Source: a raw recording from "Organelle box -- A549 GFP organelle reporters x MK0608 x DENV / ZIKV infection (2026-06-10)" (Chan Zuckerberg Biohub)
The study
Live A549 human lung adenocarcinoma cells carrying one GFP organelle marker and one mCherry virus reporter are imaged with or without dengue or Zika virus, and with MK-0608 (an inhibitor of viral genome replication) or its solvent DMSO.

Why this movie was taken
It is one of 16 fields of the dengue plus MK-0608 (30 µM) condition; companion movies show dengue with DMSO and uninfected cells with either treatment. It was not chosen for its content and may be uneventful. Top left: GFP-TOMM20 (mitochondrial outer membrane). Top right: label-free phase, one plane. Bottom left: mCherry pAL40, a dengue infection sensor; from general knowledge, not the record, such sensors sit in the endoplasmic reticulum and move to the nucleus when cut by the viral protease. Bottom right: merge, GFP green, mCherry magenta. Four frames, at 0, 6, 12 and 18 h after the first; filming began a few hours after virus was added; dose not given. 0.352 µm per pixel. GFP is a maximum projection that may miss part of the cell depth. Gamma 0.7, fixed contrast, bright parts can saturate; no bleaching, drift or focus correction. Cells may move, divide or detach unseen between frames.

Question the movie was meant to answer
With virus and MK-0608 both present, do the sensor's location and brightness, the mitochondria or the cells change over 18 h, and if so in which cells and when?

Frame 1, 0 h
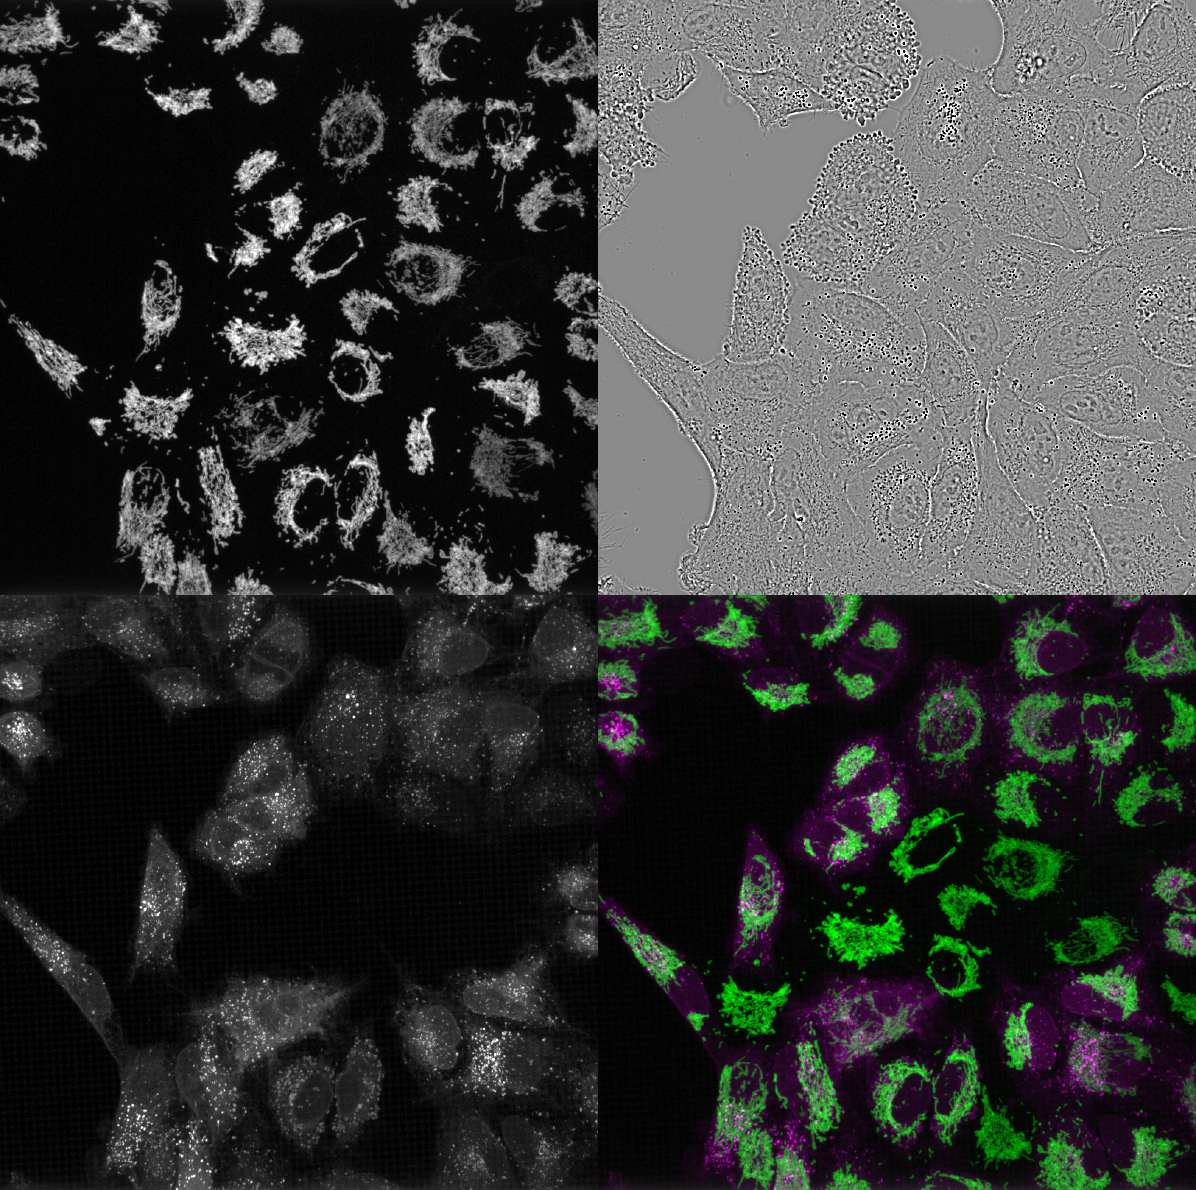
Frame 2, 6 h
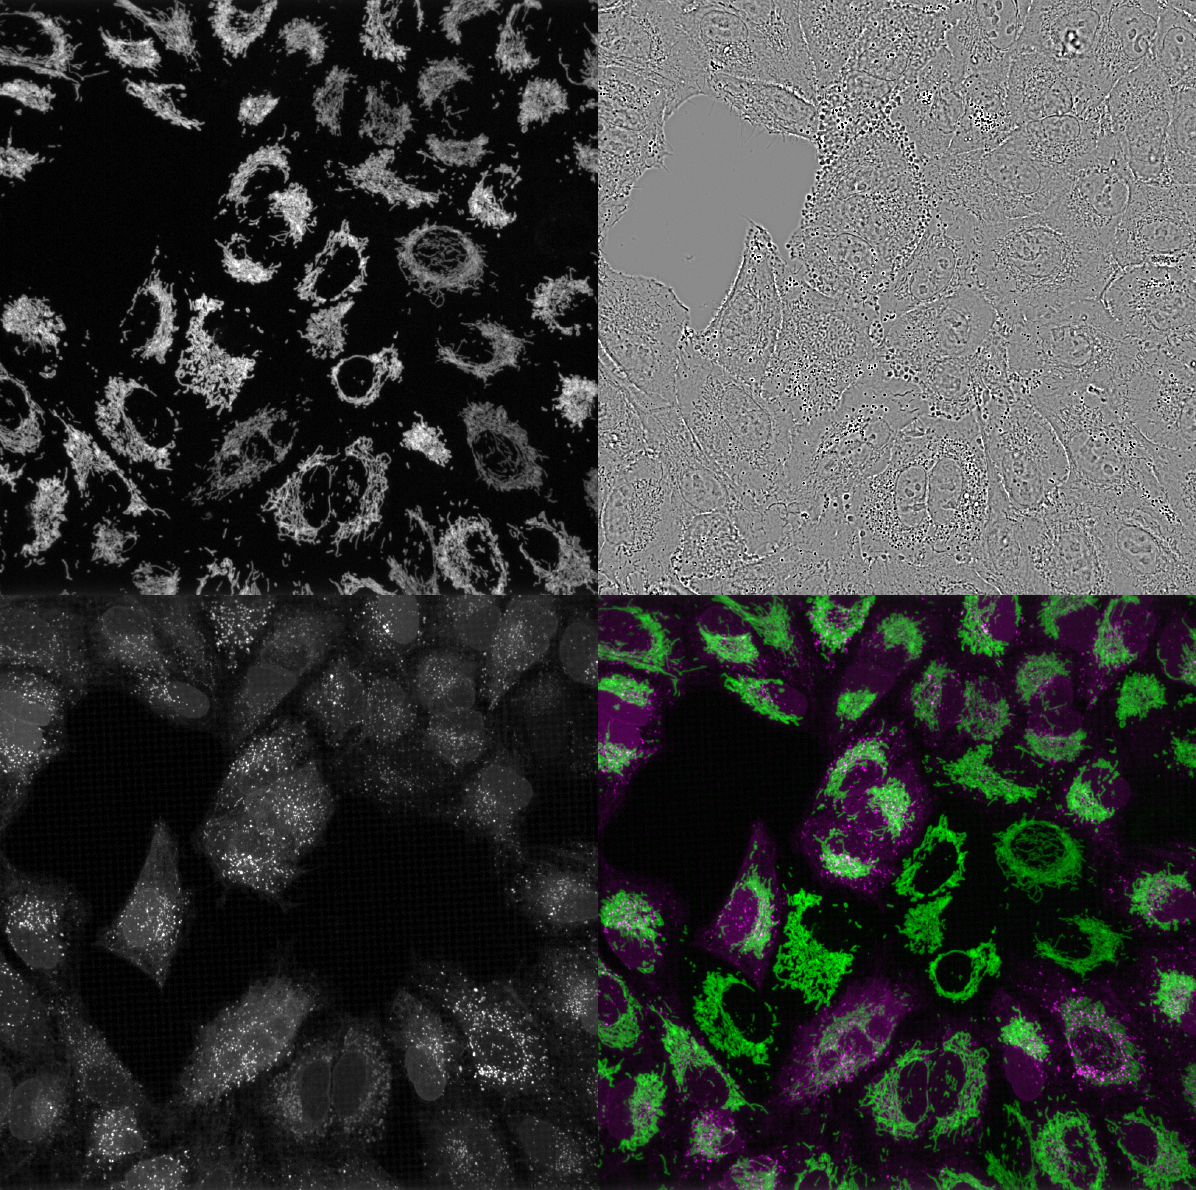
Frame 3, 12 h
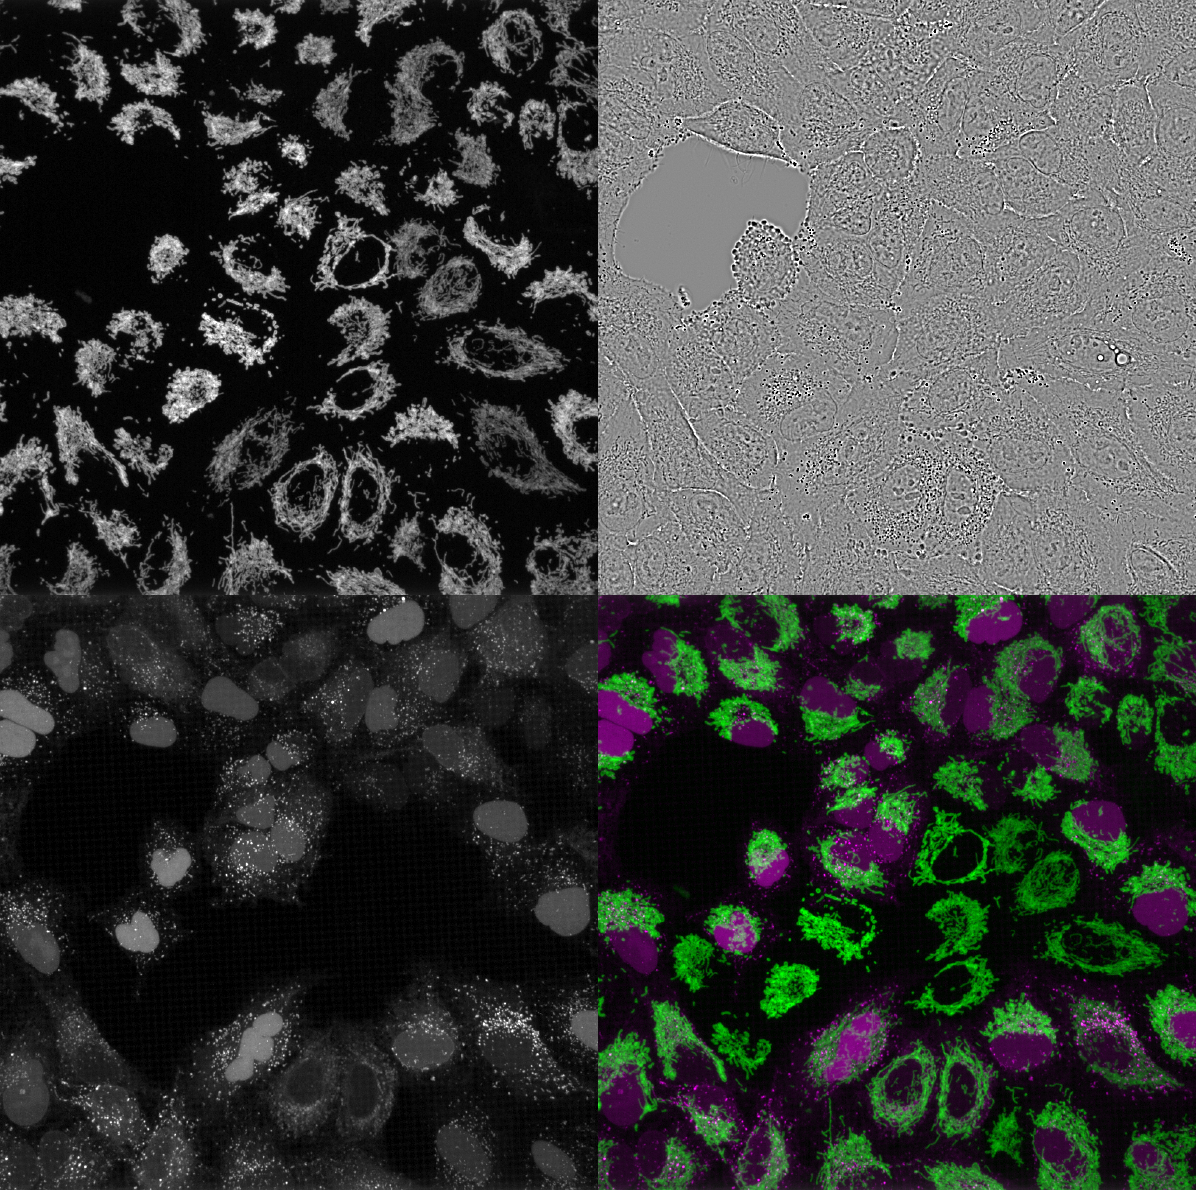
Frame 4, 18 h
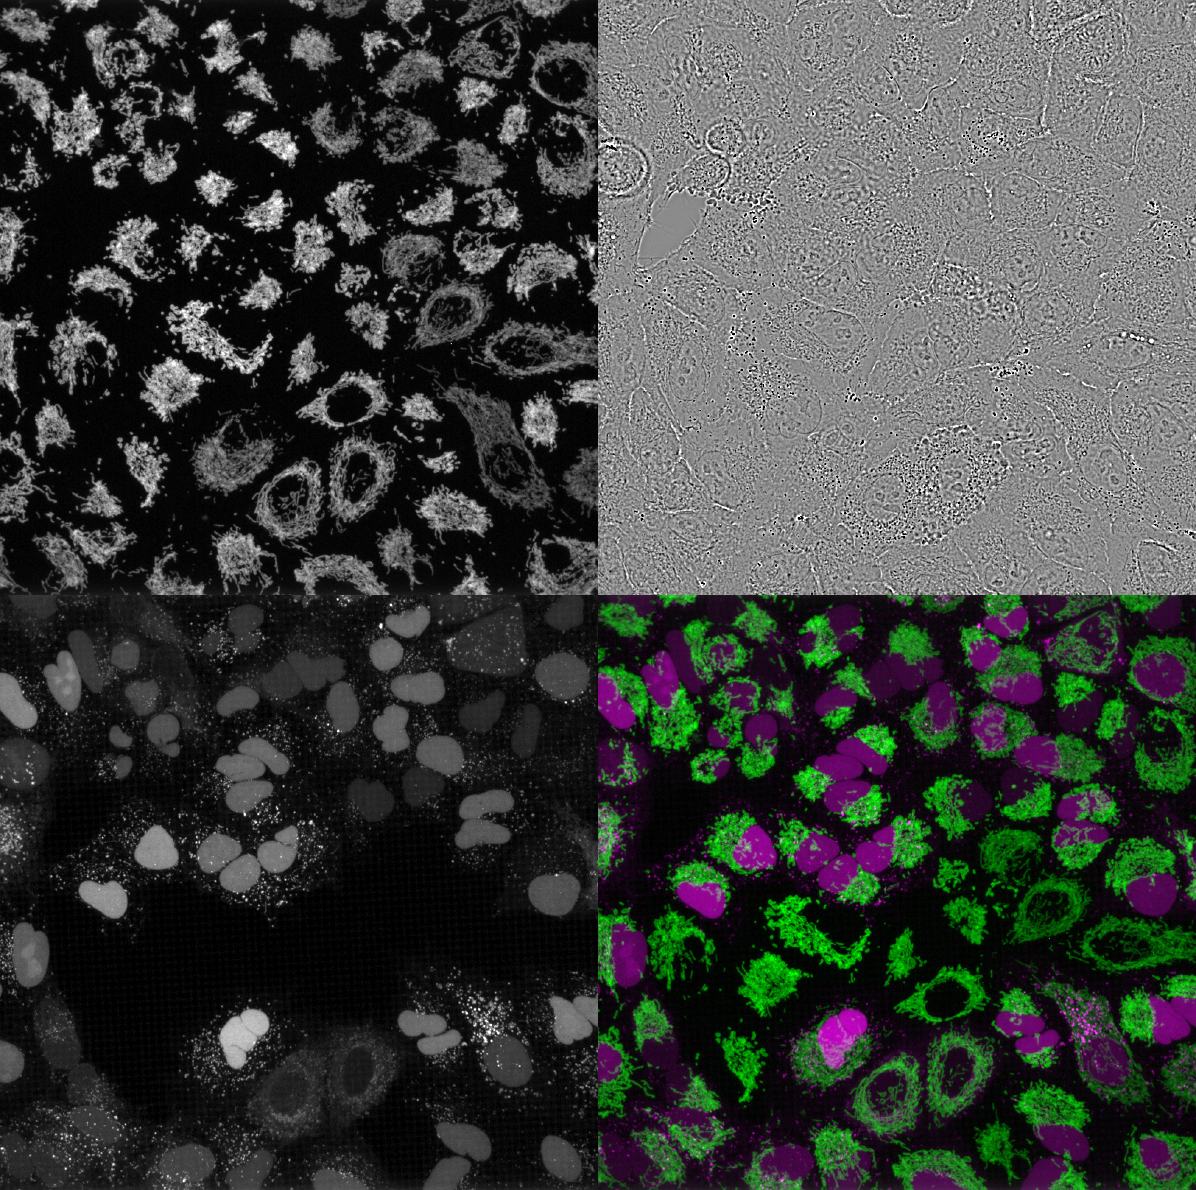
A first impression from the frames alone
Sensor enters most expressing nuclei despite the polymerase inhibitor MK-0608. In the frames, a few border nuclei fill by 6 h, many by 12 h and most by 18 h. From the earlier condition comparison, uninfected fields with the drug do not do this, and two dengue plus DMSO fields do it about 6 h sooner. Inference: protease still accumulates, either from translation of incoming genomes, from residual copying, or because the drug triphosphate builds up too slowly. A cleavage reporter may count as infected cells in which replication is largely blocked.

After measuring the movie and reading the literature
Dengue sensor still switches, later, with antiviral drug
In three fields of one well given dengue virus and the drug MK-0608, a fluorescent infection sensor still moved into most sensor-expressing nuclei by 18 h, about 6 h later than in two fields of one undrugged infected well; whether the drug caused the delay, and why the sensor still switched, is untested.

Two limits come first. Each condition is a single well, and no viral RNA, protease or replication measurement exists here, so neither the cause of the delay nor the reason the sensor still switches could be tested.

What is seen is clear. In the main field the sensor is reticular and punctate at the start, nearly unchanged at 6 h, in many nuclei by 12 h and in most by 18 h, while reticular signal disappears from the filled cells. By eye, about 50 of 58 scorable sensor-bearing nuclei are filled at 18 h, and about 45 of 54 and 42 of 50 in two more fields of that well (unblinded, approximate). Some cells never switch, including a bottom-centre pair, but an uncut cluster also persists without drug.

Automatic object counts above ratio 3 rise from 2, 3, 20 to 42 in the main field and similarly in 2 of 2 others. Two DMSO fields rise earlier: 5, 19, 30, 36 and 5, 25, 39, 43. One uninfected drugged field stays at 3, 5, 2, 0. Half-times differ by about 6 h. Diffuse sensor over mitochondria falls 34-43% in the drugged infected fields, 41-48% with DMSO and 15% in the uninfected field.

Several results cut against a tidy reading. The main field's 6 h count is no higher than the false-positive floor, so early filling at the border is by eye only. Outlines merge, miss and add nuclei. One DMSO field has fewer objects at 18 h than any drugged field, and the mitochondrial measure rose slightly in the other from 12 to 18 h. Saturation, focus and repeated frames do not explain the shift; projection could inflate ratios, but not only in infected wells, nor remove the reticular signal.

That the shift is protease cleavage is inference, well supported by the nearest paper I opened, PMC9640912, where a similar sensor moves from about 8 h after infection. I favour slowed but continuing copying (about 60%): the rise is late, whereas incoming-genome signal in a replication-defective yellow fever reporter plateaued by 7 h, and 30 µM is only 2-6 times the reported EC50 for several flaviviruses. Against this, 11 µM nearly abolished Zika antigen in Vero cells, and the drug works on dengue in A549 cells in a screen. Well differences (18%) and incoming genomes alone (13%) remain open.

What is left as new is narrow: the known shift, seen later with MK-0608 present, in three fields of one well. An end-point reading of this sensor at 18 h would call these two wells similarly infected; timing and nuclear brightness separate them.

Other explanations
1. Well difference (inoculum, density, drug potency) rather than drug effect sets the delay, or the drug was inactive: about 18%. For: one well per condition. Against: all 3 D2 fields lag both C2 fields, as an active drug predicts; but fields are not independent wells.
2. Translation of incoming genomes alone, copying fully blocked: about 13%. For: such translation is detectable without replication, and irreversible cutting can integrate weak protease. Against: late rise, most expressing cells switched, nuclear brightness not far below DMSO.
3. Late drug addition: a version of the main explanation, inseparable here; timing is not in the record.
4. Shift not due to viral protease (stress, drug, cell cycle): about 5%. Against: absent in the one uninfected drugged field; present with virus and DMSO.
5. Imaging artefact, including projection: about 1%.
6. Other: about 3%.

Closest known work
Nearest: PMC9640912 (opened, passages read). ER-anchored dengue sensor with a nuclear signal, cut by NS2B3, in U2OS cells, MOI 10: nuclear shift from about 8 h, half-maximum about 14 h, mock unchanged. Same behaviour; the passages read contain no polymerase inhibitor. Left as new: only the same kind of shift seen later with MK-0608 present, in 3 fields of one well.
PMC12928577 (opened, passages read): MK-0608 active against DENV2 in A549 cells by end-point antigen at 24 h, MOI 2. Same drug and cells; no live protease sensor. The S1 Fig caption indicates its dose response; not viewable.
PMC4862633 (opened, passages read): same compound on Zika in Vero cells; antigen nearly gone at 11 µM; addition (178 µM) could wait to about 10 h.
PMC7157815 (opened, passages read): replication-defective yellow fever reporter; an NS4B-targeting replication inhibitor (BDAA) does not affect incoming-genome signal. Different virus, luciferase.
PMC5697845 (abstract only): dengue protease sensor with nuclear shift, for titration.

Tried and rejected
First segmentation returned nothing. The second counted whole uninfected cells as nuclei; a stricter filter missed obvious filled nuclei; both dropped for edge-based selection. Its outlines were checked at 18 h in the three drugged fields: it finds most visible filled nuclei but merges, misses and adds some, so counts are objects. Lobed nuclei not used as evidence of infection, since uninfected cells show them too. Cells not tracked across 6 h gaps.

